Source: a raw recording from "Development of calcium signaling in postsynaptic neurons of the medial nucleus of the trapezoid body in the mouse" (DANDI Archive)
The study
The medial nucleus of the trapezoid body (MNTB) is an auditory brainstem relay of glycinergic neurons, each driven by a giant glutamatergic synapse, the calyx of Held. The authors imaged calcium in slices from mice aged one day to three weeks, spanning hearing onset (about day 12), while giving transmitter receptor agonists or trains of electrical stimuli.

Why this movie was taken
It is one of many recordings made to compare ages and receptors; it was not chosen for what it shows and may be uneventful. The slice is from a postnatal day 21 mouse, sex not recorded, with AMPA (agonist of AMPA-type glutamate receptors) applied; time and dose are not stored. Widefield GCaMP fluorescence brightens as calcium rises. Left: fluorescence at fixed contrast, not bleach-corrected. Right: dF/F against the first 40 s, roughly bleach-corrected, from -7% (black) to +21% (white); dark grey is no change. Paired light and dark edges suggest movement, slowly darkening cells may be bleaching, and bands or uniform shifts may be optical. Motion was not corrected. Every second raw frame is shown, 4x4 binned: 100 frames, about 6 s apart, 0 to 594.6 s. Scale not recorded.

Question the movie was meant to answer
Does calcium in MNTB cells change during AMPA application at this age and, if so, when, in which cells and for how long?

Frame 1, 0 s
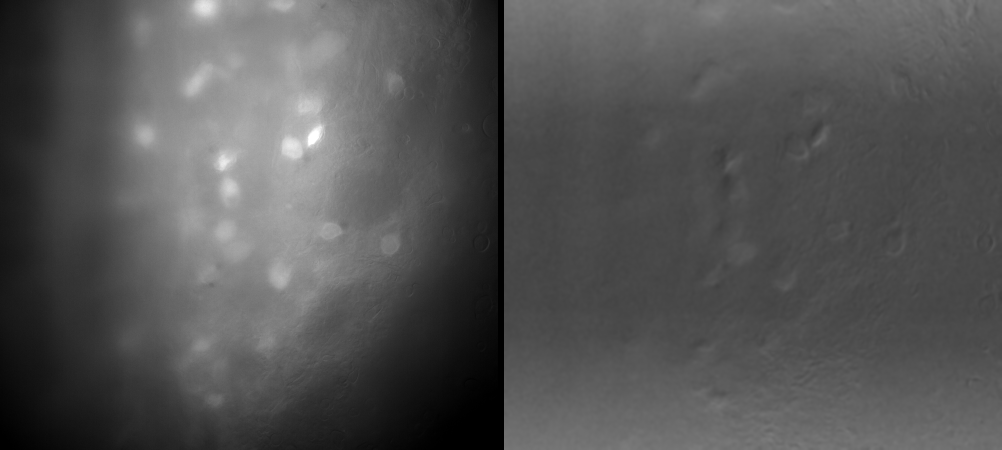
This slice holds principal neurons of the MNTB, glycinergic cells that turn excitation from the cochlear nucleus into precisely timed inhibition for other auditory brainstem nuclei. Each is normally driven by one calyx of Held, whose glutamate opens fast AMPA receptors on the cell body. At three weeks, past hearing onset, work elsewhere shows these receptors are mostly rapid, GluA4-rich types, and strong potassium currents and calcium buffering keep responses brief. Bath AMPA bypasses the calyx and tests the postsynaptic cell directly: calcium could enter through calcium-permeable AMPA receptors, through voltage-gated channels opened by depolarisation, or both, and then be cleared by pumps, exchangers and mitochondria.

For now the neurons appear to be at rest. Some two dozen rounded or elongated somata stand out by GCaMP fluorescence above a haze of deeper, out-of-focus tissue, and their dF/F is close to no change. The thin paired edges on several somata point to slight tissue displacement, and the broad bands are optical, so neither indicates calcium entry. Somata differ widely in baseline brightness, which could reflect reporter expression, depth or resting calcium; the brightest, angular cell may be stressed and calcium-loaded, but one frame cannot show that.

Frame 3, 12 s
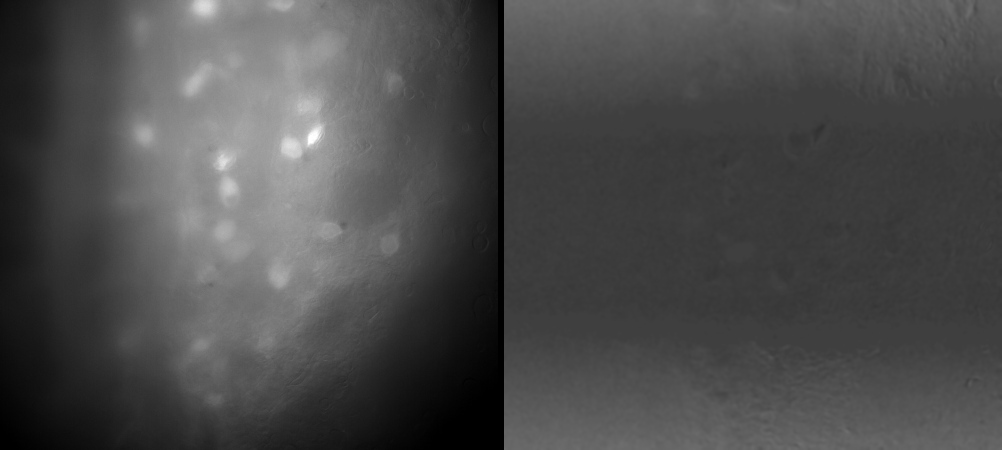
The MNTB neurons remain at rest: over these 12 s no soma shows a calcium rise, and raw GCaMP brightness drifts down only slightly and in step from cell to cell. The paired edges around the brightest somata weaken and change sides, as expected of tissue settling slightly rather than of calcium entering the cells.

One blurred, deeper soma low in the central column behaves differently: it starts above its surroundings across its whole body and loses nearly a fifth of that contrast by 12 s, while the similarly blurred soma just above it loses well under a tenth. A residual calcium load being cleared, reporter loss or a local focus shift would look the same, and one short interval cannot separate them. General bleaching is unlikely to act so unequally on neighbours.

The quiet fits mature principal neurons, which in other work have negative resting potentials held by low-threshold potassium channels and usually fire only when the calyx drives them. Either AMPA has not reached the cells or it has not yet raised somatic calcium detectably; the movie cannot say which.

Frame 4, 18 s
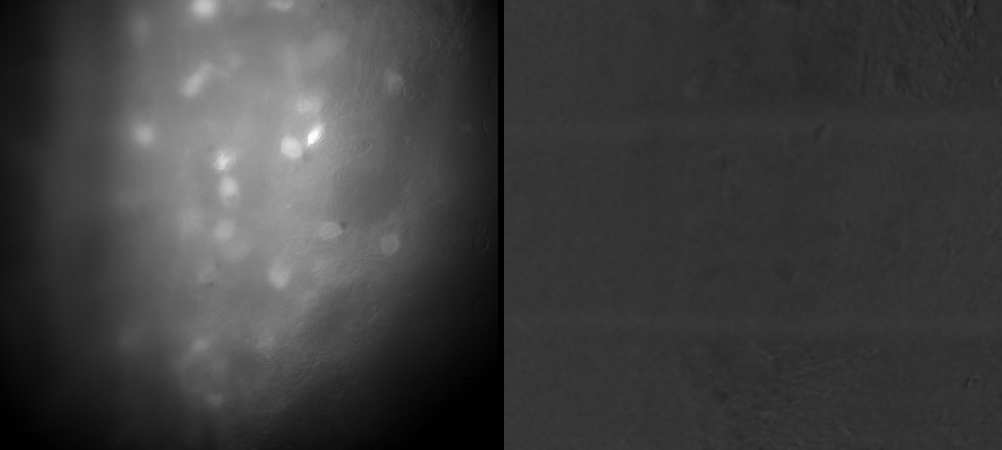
The MNTB neurons are still at rest at 18 s, with no soma brightening in raw GCaMP fluorescence or rising above its surroundings in dF/F. The whole field, including cell-free tissue, darkens slightly as the bands change, so this is an optical shift and not calcium leaving the cells. The blurred soma low in the central column keeps dimming: it is still visible in raw fluorescence but has lost about a quarter of its starting contrast. A one-way fade gives no support for spontaneous activity, which would produce repeated rises.

One neuron in that column shows a bright cap of cytoplasm and a thin rim around a dimmer oval. The oval is probably an off-centre nucleus that excludes GCaMP, as is typical of principal neurons and of cells not overfilled with reporter. Its neighbour, with patchy, very bright fluorescence, may be less healthy, but it too is steady. With calcium entry and removal apparently in balance in the other cells, they still provide a baseline, and nothing yet shows that AMPA has reached them.

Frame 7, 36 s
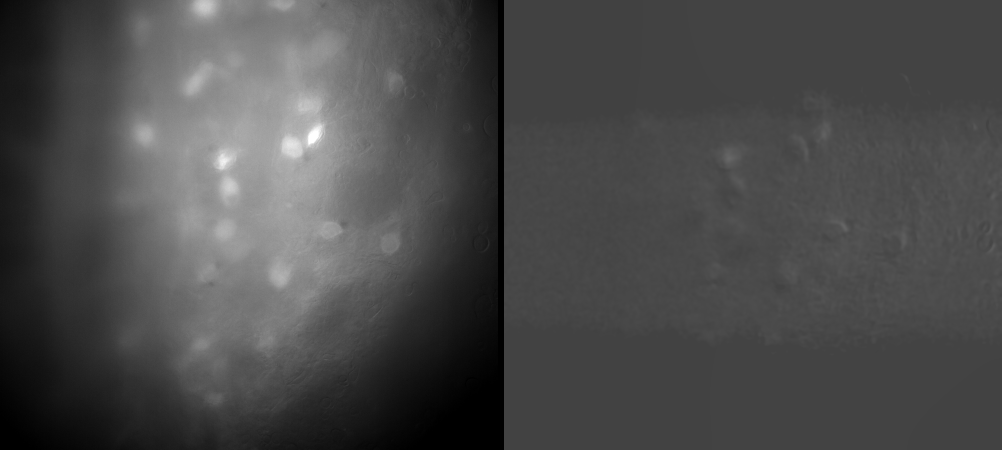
The MNTB neurons still show no clear calcium response, but the slice has begun to shift. From 24 to 36 s several somata gain a thin bright crescent, mostly along the same upper right side. Calcium entering through somatic AMPA receptors or voltage-gated channels should spread through the cytoplasm within a second or so and brighten the whole cell body, so matching one-sided rims on separate neurons fit displacement or a small focus change better. The wider brightening, which includes cell-free tissue, is optical.

The patchy, very bright soma in the central column is the least certain case: a broader patch of it brightens steadily by a few percent, and the angular cell does so more weakly. A slow calcium rise in these possibly stressed cells is conceivable, but bright, uneven cells also exaggerate movement, and the raw fluorescence barely changes. Most somata remain near baseline, so AMPA's arrival is not established.

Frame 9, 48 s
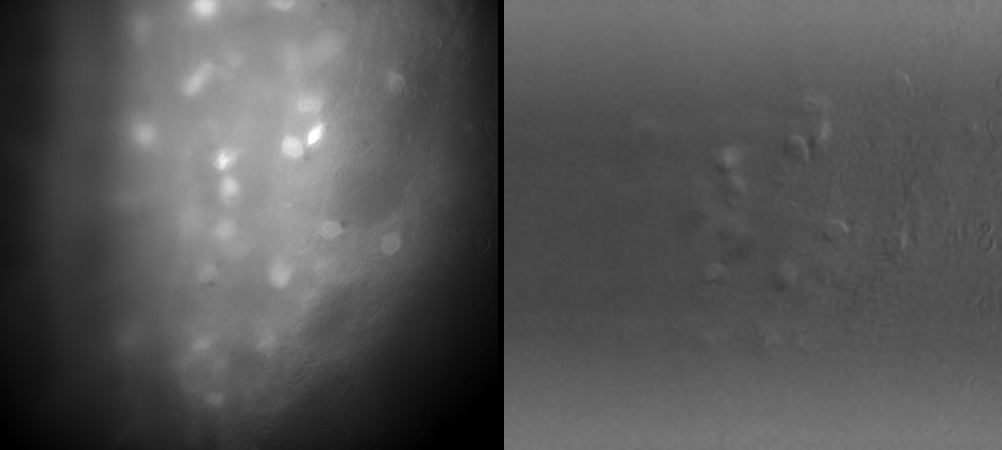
The MNTB neurons still show no calcium rise that can be separated from movement, while the slice keeps drifting slowly. The upper right rims persist on several somata, and dark lower left flanks become clearer beside some of them, including the rounded cell next to the angular one. Calcium entry has no reason to lower fluorescence on the same side of separate neurons, so this pairing strengthens the case for displacement. The patchy soma now has a dark flank too and its bright patch has stopped growing, which weakens the idea of a slow calcium rise there.

Lower in the central column, the blurred soma that has been fading since the start has lost nearly half its contrast, while the one just above it keeps over nine tenths. A fading so confined to one cell is more than bleaching. It may be losing reporter or resting calcium, although a deep cell slipping out of focus would look alike. The brightening toward the top and bottom of the field ignores cell boundaries and is optical. Whether AMPA has reached these neurons remains unknown.

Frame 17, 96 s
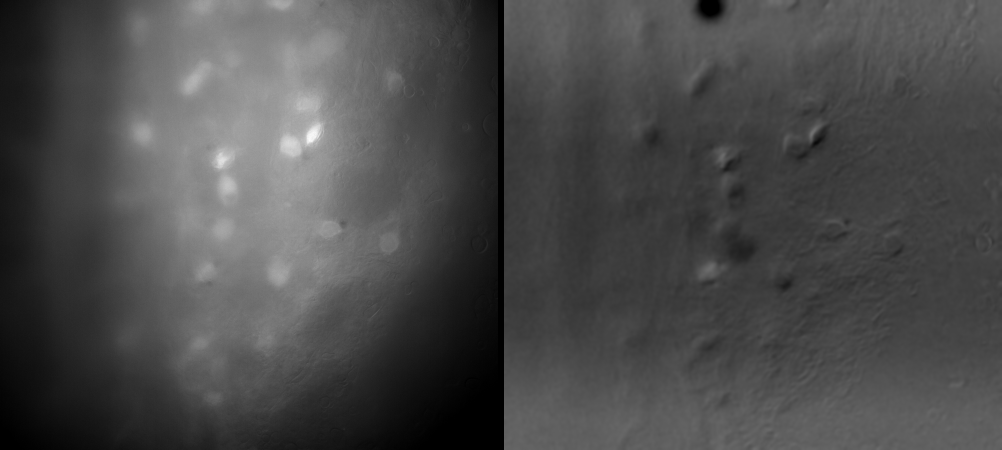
One MNTB neuron, at the top edge of the field, loses most of its GCaMP signal while the others show no clear calcium response. This bright soma is steady until 66 s, loses about a quarter of its contrast by 72 s and well over half by 84 s, then levels off near a third by 96 s, below the dF/F display limit. It has no bright partner edge and nearby somata move only slightly, so displacement alone is unlikely. Probably either a raised resting calcium level fell as pumps and exchangers cleared it, or a failing membrane let the reporter leak out; a local focus change remains possible. A single cell losing signal does not establish AMPA's arrival.

The blurred soma low in the central column continues its slower fade and has lost about three quarters of its starting contrast, perhaps the same kind of failure at a gentler pace, or defocus of a deep cell. Other somata now pair a bright upper left side with a dark lower right side, as expected if the slice's drift has changed direction. The small soma low in the central column brightens gradually and looks crisper in raw fluorescence. A slow calcium rise is possible, but refocusing would also sharpen it.

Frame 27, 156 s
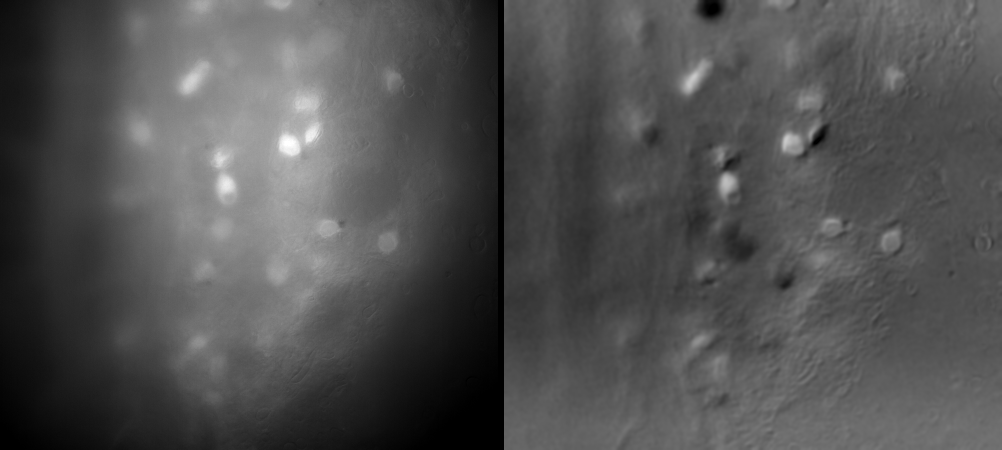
MNTB neurons now raise calcium, the first convincing response and the likeliest sign that AMPA has arrived. The neuron with the off-centre oval leads: it climbs slightly by 144 s and by 150 s its signal above the surroundings is about half again its earlier level. Nearly all the other responders join at 156 s, brightening across most of the cell body in both raw GCaMP and dF/F. The strongest are the elongated upper left cell and the rounded neighbour of the angular cell; the soma above the angular pair, the two right-hand somata, the small upper right one, a few near the top and some low in the field also rise. In the leading neuron the oval stays dimmer than the surrounding cytoplasm, as expected of a nucleus excluding the reporter. Drift could not brighten whole somata so abruptly.

Depolarisation through AMPA receptors probably opens voltage-gated calcium channels, perhaps adding to entry through the receptors themselves. The one-frame lead could mean easier drug access or greater excitability. The diffuse brightening between cells may include dendrites or deeper neurons.

The patchy and angular somata, the blurred central cells and the faded top-edge cell show no clear rise of their own; poor health, depth or later drug arrival could explain this.

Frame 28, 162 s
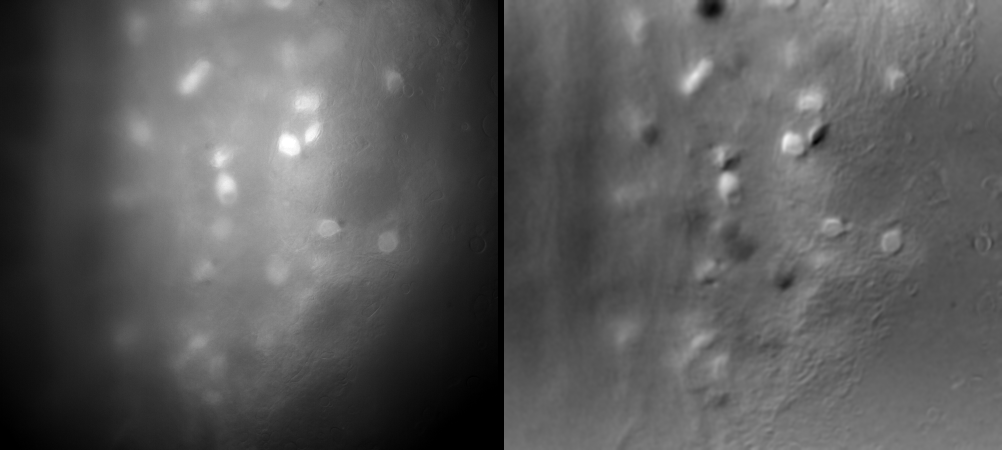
The MNTB response is spreading to more neurons while the first responders hold their calcium near the level reached at 156 s. The elongated cell, the rounded neighbour of the angular cell and the neuron with the off-centre oval stay bright with little further change. The soma just above the angular pair keeps climbing strongly, the two right-hand somata a little, and blurred somata near the top and upper left now emerge more clearly. These later cells are probably deeper, so AMPA may reach them later, although differences in receptor number or excitability could also stagger the rises.

GCaMP usually decays within a second or so, so the plateau suggests that calcium entry continues and roughly balances removal. AMPA receptors desensitise, but a small residual current could sustain depolarisation.

The haze also brightens, and most strongly among the responding cells rather than evenly across the field. Dendrites and deeper neurons out of focus are therefore its likeliest source, though an optical shift may contribute. The patchy and angular somata still show mainly displacement edges.

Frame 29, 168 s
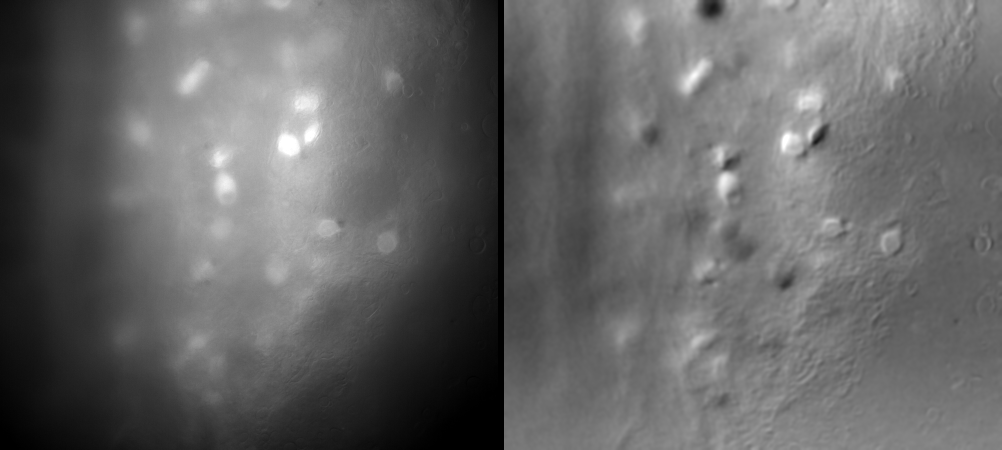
The MNTB response stands at a plateau at 168 s: nearly every responder keeps the calcium it had gained by 162 s. Above their surroundings, the elongated cell and the soma above the angular pair remain about three quarters brighter than before the response, the neuron with the off-centre oval, the rounded neighbour of the angular cell and the nearer right-hand soma about two thirds, and the farther right-hand soma about two fifths. The right-hand somata look less distinct in dF/F mainly because the tissue around them is catching up, not because their cell bodies have emptied.

The haze among the cells is now more than a tenth brighter than before the response and still rising, while tissue at the margins of the nucleus gains less. Scattered light from deeper neurons and dendrites filling with calcium fits this pattern better than a uniform optical shift. Their later rise suggests that AMPA takes longer to diffuse to them than to the crisp, shallower somata.

With GCaMP able to decay within seconds, a level held from 156 to 168 s implies that calcium entry and removal are nearly balanced. Desensitised AMPA receptors passing a small steady current could keep voltage-gated calcium channels partly open.

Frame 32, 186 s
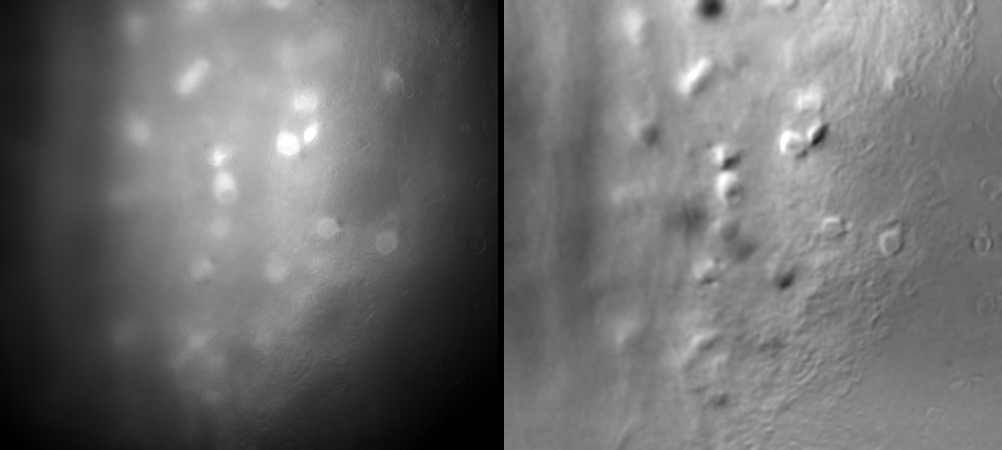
The MNTB response begins to wane in the somata, and the same cells start to swell. Measured above their surroundings, most responders lose only a modest part of their gain from 168 to 186 s, so calcium entry is probably tapering slowly as AMPA receptors desensitise, calcium channels inactivate or the drug washes past. Removal alone, which takes seconds or less in healthy neurons, would be faster. The haze among the cells keeps brightening to its peak, so deeper neurons and dendrites probably still hold their calcium.

Somatic outlines, unchanged in size before the response, now widen: the rounded neighbour of the angular cell gains nearly a tenth in radius from 168 to 186 s, and the neuron with the off-centre oval and the farther right-hand soma also enlarge. Drift was already under way earlier without enlarging them, so focus is an incomplete explanation. Sustained sodium and chloride entry drawing in water is likely; in other neurons such ion accumulation increases cell volume (PMC10471688). Swelling also spreads the reporter over a wider profile, so part of the dimming in the rounded cell's centre may be dilution.

A blurred area left of the central column darkens gradually, without a soma's outline. Deeper tissue moving out of focus or an optical shadow is likelier than falling calcium.

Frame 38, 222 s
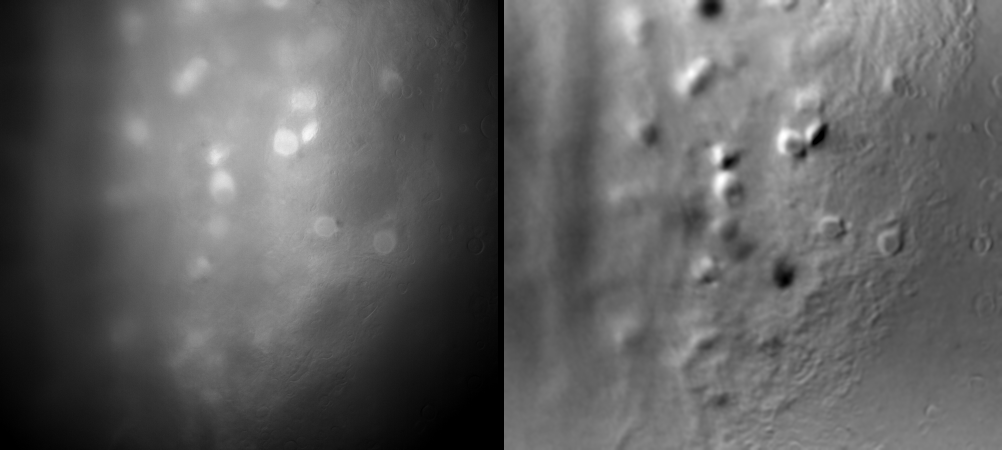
A second MNTB neuron, the rounded soma to the right of the small low central one, now loses its GCaMP signal, while the other cells swell and the AMPA response keeps waning. This soma, which had not clearly responded, is stable until 210 s, loses half its contrast by 216 s and almost all by 222 s, when it has merged with the haze in raw fluorescence. Its neighbours barely move over those 12 s, so drift is unlikely, and because it falls below its own starting level this is not just AMPA-evoked calcium being cleared. Probably its membrane failed and reporter leaked out, although a fall from raised resting calcium remains possible. AMPA-driven swelling could have contributed, but the top-edge cell faded before any response, so slicing damage may suffice.

The rounded neighbour of the angular cell is by 222 s more than a fifth wider in radius than before the response, the elongated cell is broadening, and the spindle-shaped nearer right-hand soma is becoming round. Enlargement of cells in different places and at different depths points to water following ions inward rather than to focus alone.

The two right-hand somata have nearly returned to their earlier signal, while the elongated cell, the soma above the angular pair, the rounded cell and the off-centre-oval neuron still keep about half of their rise. The angular soma darkens more broadly, mixing drift with perhaps bleaching.

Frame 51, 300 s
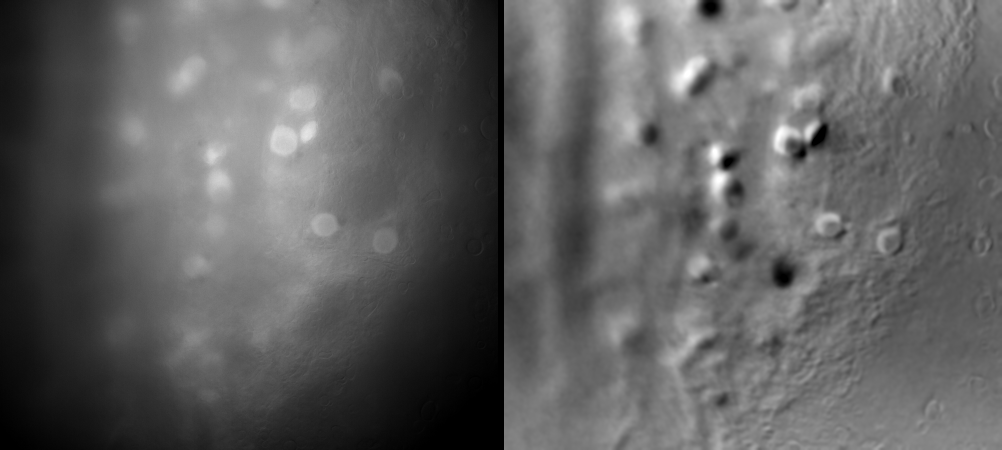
The MNTB neurons are still swelling while their calcium response drains slowly away. From 222 to 300 s the elongated cell broadens markedly, to more than one and a half times its width before the response, and the nearer right-hand soma completes its change from a spindle to a disc. Followed as they move, the elongated cell, the off-centre-oval neuron and the rounded neighbour of the angular cell still stand somewhat above their earlier signal, whereas the farther right-hand soma has returned to it. The paired edges in dF/F, with bright left flanks opposing darker right sides, come from displacement and enlargement together and cannot be read as sustained calcium.

The nearer right-hand soma brightens again from about 264 s, after falling nearly back by 210 s. A slow, solitary rise does not look like a second drug arrival. Its outline softens as it brightens, so swelling and a shift in focus probably contribute, though faltering calcium removal or renewed depolarisation in a stressed cell is possible.

A blurred soma left of the cell above the angular pair also begins to emerge. The two faded somata stay dark. Their lack of recovery fits reporter loss, although a lasting fall in calcium cannot be excluded.

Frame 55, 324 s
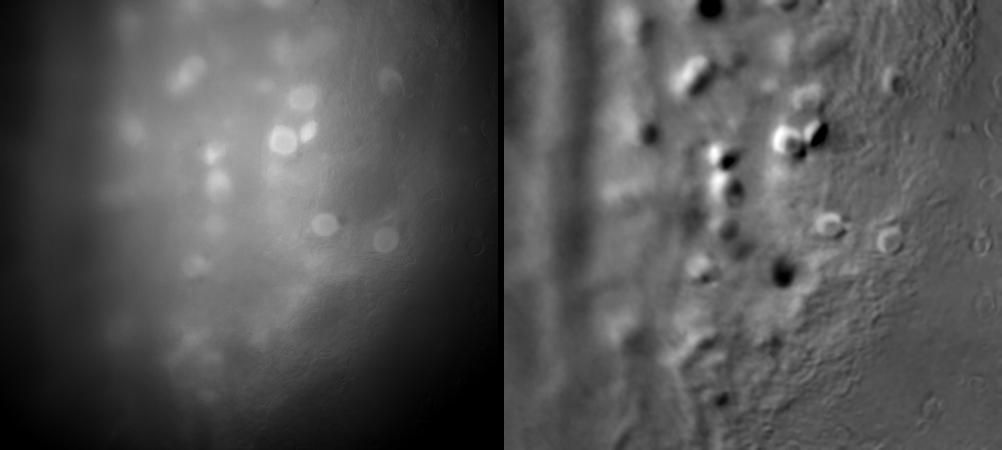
The MNTB neurons are nearly steady from 300 to 324 s, with no second population-wide calcium rise. The nearer right-hand soma, which had been climbing slowly, now holds its raised GCaMP signal across the cell body without clear further gain. Calcium entry and removal may have reached a new balance there, or the swollen cell may simply have settled at a new depth in focus. A progressive membrane failure would be expected to bring either a continuing rise or reporter loss, so this pause weakens that reading without excluding it.

The two faded somata remain dark, so whatever cost them their signal has not reversed even though the AMPA response has waned. The somata that enlarged show no return toward their earlier size, so the ions and water they took up have not been cleared. Drift has slowed, but the displacement already present still distorts dF/F on the brightest cells.

The small blurred soma left of the cell above the angular pair is clearer than at 300 s. With no abrupt rise, this fits a deeper or swelling cell coming into focus better than calcium entry.

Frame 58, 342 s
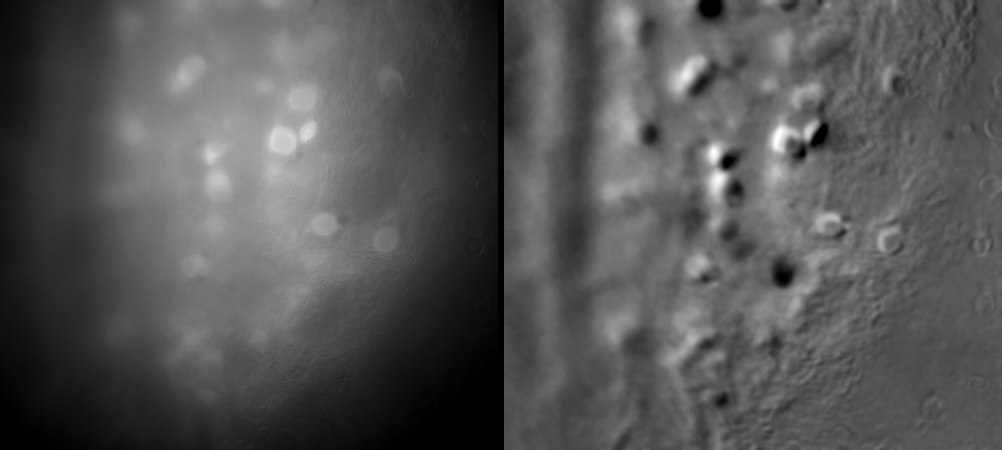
The MNTB neurons stay steady from 324 to 342 s: no soma gains or loses calcium abruptly, and the enlarged cells keep their size. If any AMPA remains in the slice, it no longer drives a detectable new change, perhaps because the receptors stay desensitised or the drug has largely washed away; the movie cannot separate these.

The nearer right-hand soma keeps its modest rise across the cell body without growing further or losing reporter. This supports a new balance of calcium entry and removal over rapid membrane failure, although a small lasting focus change could look similar. The two faded neurons show no recovery, still consistent with reporter loss.

The paired edges on the brightest cells are unchanged, so the slice is nearly still, but its earlier displacement continues to complicate any small residual calcium load. The blurred soma left of the cell above the angular pair goes on emerging by small, uneven steps, which still favours a slow change of focus or cell size over a calcium transient.

